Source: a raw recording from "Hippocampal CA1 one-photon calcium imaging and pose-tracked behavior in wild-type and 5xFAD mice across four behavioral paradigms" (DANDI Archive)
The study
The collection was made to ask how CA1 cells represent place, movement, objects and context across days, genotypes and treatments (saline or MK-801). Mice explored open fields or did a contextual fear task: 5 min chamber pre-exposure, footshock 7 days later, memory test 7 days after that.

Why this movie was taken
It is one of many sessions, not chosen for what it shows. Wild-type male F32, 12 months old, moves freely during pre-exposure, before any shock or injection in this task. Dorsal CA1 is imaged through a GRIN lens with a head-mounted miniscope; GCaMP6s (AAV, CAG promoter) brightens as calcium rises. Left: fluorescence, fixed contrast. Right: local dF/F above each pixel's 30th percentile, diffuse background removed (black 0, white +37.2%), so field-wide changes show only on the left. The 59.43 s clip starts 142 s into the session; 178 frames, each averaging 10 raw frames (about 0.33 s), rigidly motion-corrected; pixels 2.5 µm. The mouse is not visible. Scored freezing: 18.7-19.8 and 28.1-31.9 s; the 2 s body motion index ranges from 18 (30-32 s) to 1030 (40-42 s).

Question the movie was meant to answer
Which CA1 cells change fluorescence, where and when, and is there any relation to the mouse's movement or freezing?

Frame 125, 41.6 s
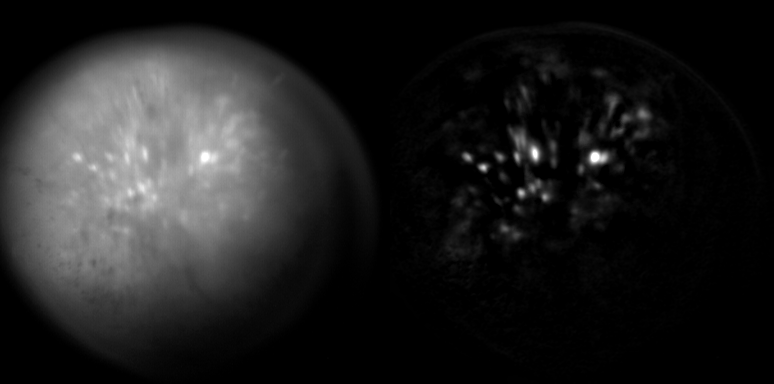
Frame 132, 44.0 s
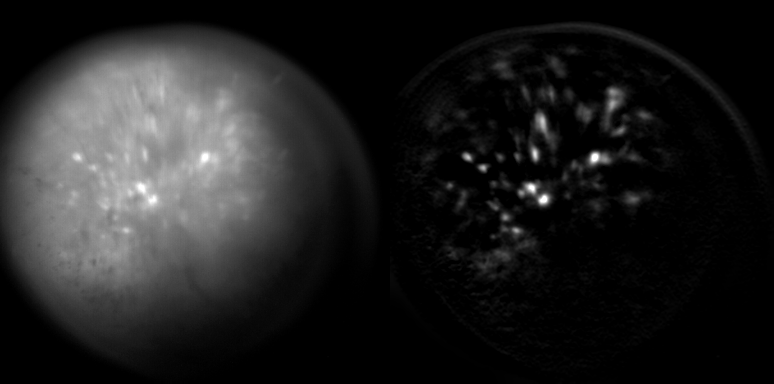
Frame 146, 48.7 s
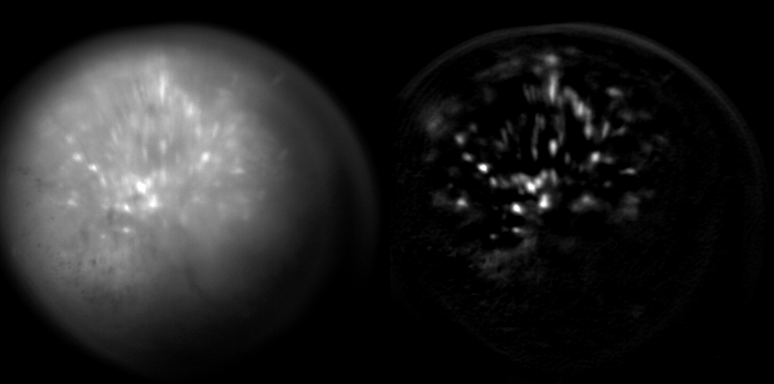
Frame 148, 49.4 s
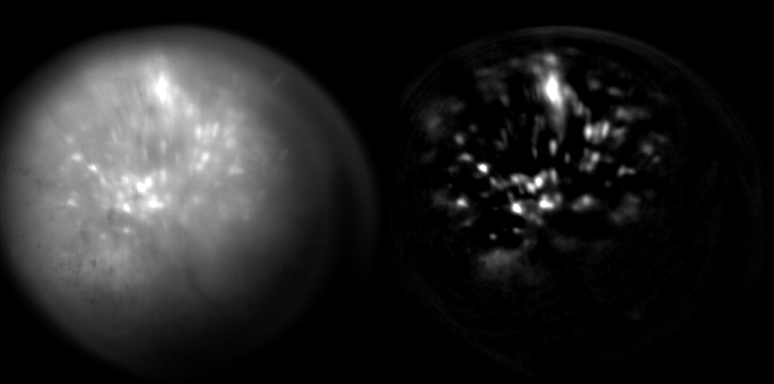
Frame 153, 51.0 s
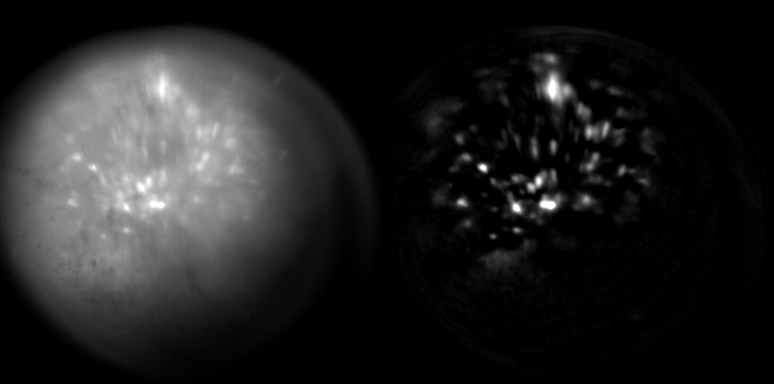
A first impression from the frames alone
Slow outward progression along a chain before and during the surge, near calcium-microwave speed. The notes treat the chain as several cells clearing calcium together. The frames look more ordered. The long element is strongest at 45.0-45.7 s, the brightest part lies farther along the curve at 47.3 s, the far beads lead by 48.7 s, and the row at the outer end is strong at 49.0-49.4 s. By eye, and using the scale of earlier notes, this covers roughly 100 µm in 3.5-4 s, or about 25-30 µm/s. That is close to the 5-25 µm/s cited for microwaves (PMC11265795), so the summary's rejection of microwaves for the surge may not hold for this neighbouring chain. The largest margin shift (43-45 s) falls at the start, and separate cells firing in sequence remain possible.

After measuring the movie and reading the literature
Bead chain lights in two steps, no wave
A chain of bright spots in a mouse's hippocampus that seemed to carry a slow calcium wave lit up mainly in two separate steps about four seconds apart, although a genuine slow wave does cross the same tissue in a later recording of this mouse.

The first reader saw bright spots along a CA1 chain brighten outward over about four seconds and suggested a slow calcium microwave. What cannot be tested here comes first: there is one event in one clip, no full-rate data, no rest of session and no mouse position.

The spots and their gross timing are real. So is the reader's number: leaving out the inner 40 µm beside the surge, onsets fit 28 µm/s with rho 0.82, which only about 7-8% of random chains match. But that is the average between two groups. The elongated element rises at 43.95-44.21 s, within one averaged frame; the outer row rises at 48.0-48.5 s; the inner end rises at 48.2-48.8 s, with the outer row. A two-level step fits better than a line at every crop, and in 199 of 200 jittered lines. Steps are also preferred on about 91% of random chains in this movie, as expected of ordinary separate activations.

Would a wave have been seen? Synthetic 25 µm/s waves added to the real background at the chain's strength gave a line in 23 of 23 cases; at half that strength only 57%. A weak or broken wave is therefore not excluded. Evidence leaning that way: small gradients inside both groups, a bridge event at 45.9 s, and two overlapping scan windows with local order, though those run inward along the chain and the movie-wide test is not significant (p 0.20).

Frame averaging (0.33 s) and optical blur could have produced the small within-group gradients and hidden finer order; they cannot produce a four-second gap. The right panel's background subtraction is not the cause, as the left panel shows the same pattern. Rim movement overlaps both steps, but cell texture moves under 0.25 px. A clip chosen from a longer session cannot show whether the pattern recurs.

One of five other movies does contain slow waves: the same mouse in the memory test, about two weeks later. A patch about 200-320 µm across, dF/F up to 2.5, crosses the field at about 25 µm/s between about 32 and 55 s, and a second appears near 54 s. This same chain, mapped by image registration, is crossed at 28-29 µm/s with R2 0.99, and there the line is strongly preferred. The other four movies show no ordered spread above chance.

The best reading of the submitted event is two mainly separate activations of neighbouring units (0.83); their identity and cause are untested. The nearest paper opened is PMC11265795: AAV-synapsin GCaMP microwaves, 200-300 µm, 5-25 µm/s. The later movie resembles these, with a CAG promoter and a miniscope; its cause is inferred, not tested, and it is one mouse. It is not the submitted finding but deserves its own check, since such waves would contaminate that session's traces.

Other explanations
1. Ordered sequence of separate cells along the chain (steps at about 44, 45.9 and 48.3 s). For: rho 0.82 from 40 µm; bridge at 45.9 s. Against: one instance; inner end late; bridge also lit earlier, at about 42.2-43 s; only three groups. Cannot be separated from chance with one event. Likelihood 0.10.
2. Microwave at 5-30 µm/s. For: average 28 µm/s from 40 µm, equal to the S3 wave on the same chain; same mouse and tissue. Against: step beats line, no advancing front, peak about 0.2-0.35 dF/F against up to 2.5 in S3. A weak or interrupted wave is not excluded, since detection at amplitude 20 was poor. Likelihood 0.04.
3. Motion or focus as main cause. For: rim excursions overlap both steps. Against: cell texture under 0.25 px and element lit after the rim returns. Axial focus was not measured separately. Likelihood 0.02.
4. Slow conduction inside one process. For: about 0.26 s lag in the element. Against: below one averaged frame; two blurred cells give the same. Explains only the element. Likelihood 0.01.

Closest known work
PMC11265795 (passages opened), nearest: CA1 Ca2+ microwaves after AAV-synapsin GCaMP, 200-300 µm, 5-25 µm/s, plateau-like, titre dependent, two-photon. The S1 chain lacks a graded front. The S3 event of this mouse is similar in size (about 200-320 µm) and at about 25 µm/s on the main path, at or just above the top of that range; it differs in CAG promoter, one-photon optics and free movement. Nothing about the S1 chain is left as new; a CAG/miniscope example in S3 would be a new case of a known kind.
PMC4770289 (passages opened): kainate-evoked spreading waves in CA1 of freely behaving mice, about 1 cm/min (about 167 µm/s); faster, field-wide, drug-induced. 
PMC12517686 (passages opened): synchronous CA1 ensembles in novel exploration, 25 ms windows; too fast to compare with 0.33 s frames.
PMC10998915 (abstract opening only): GCaMP6s in dentate gyrus induces seizures. 
PMC12933062 (abstract opening only): place cells lack topography.

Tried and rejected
NMF: blurred parts, not used. First synthetic control failed at 10 and 25 µm/s because the window was too short; redone on noise and on real background. First order scan crashed on movie four; rerun on all six. My earlier statement that the strongest local order 'lay elsewhere' was incomplete: two lesser windows lie beside the chain and were tested. My earlier statement that the outer row has no outward order was too strong. S3 wave B speed not used: 141 µm/s along my line against about 30 in the scan. Not runnable: 29 Hz data, rest of session, mouse position, axial focus.

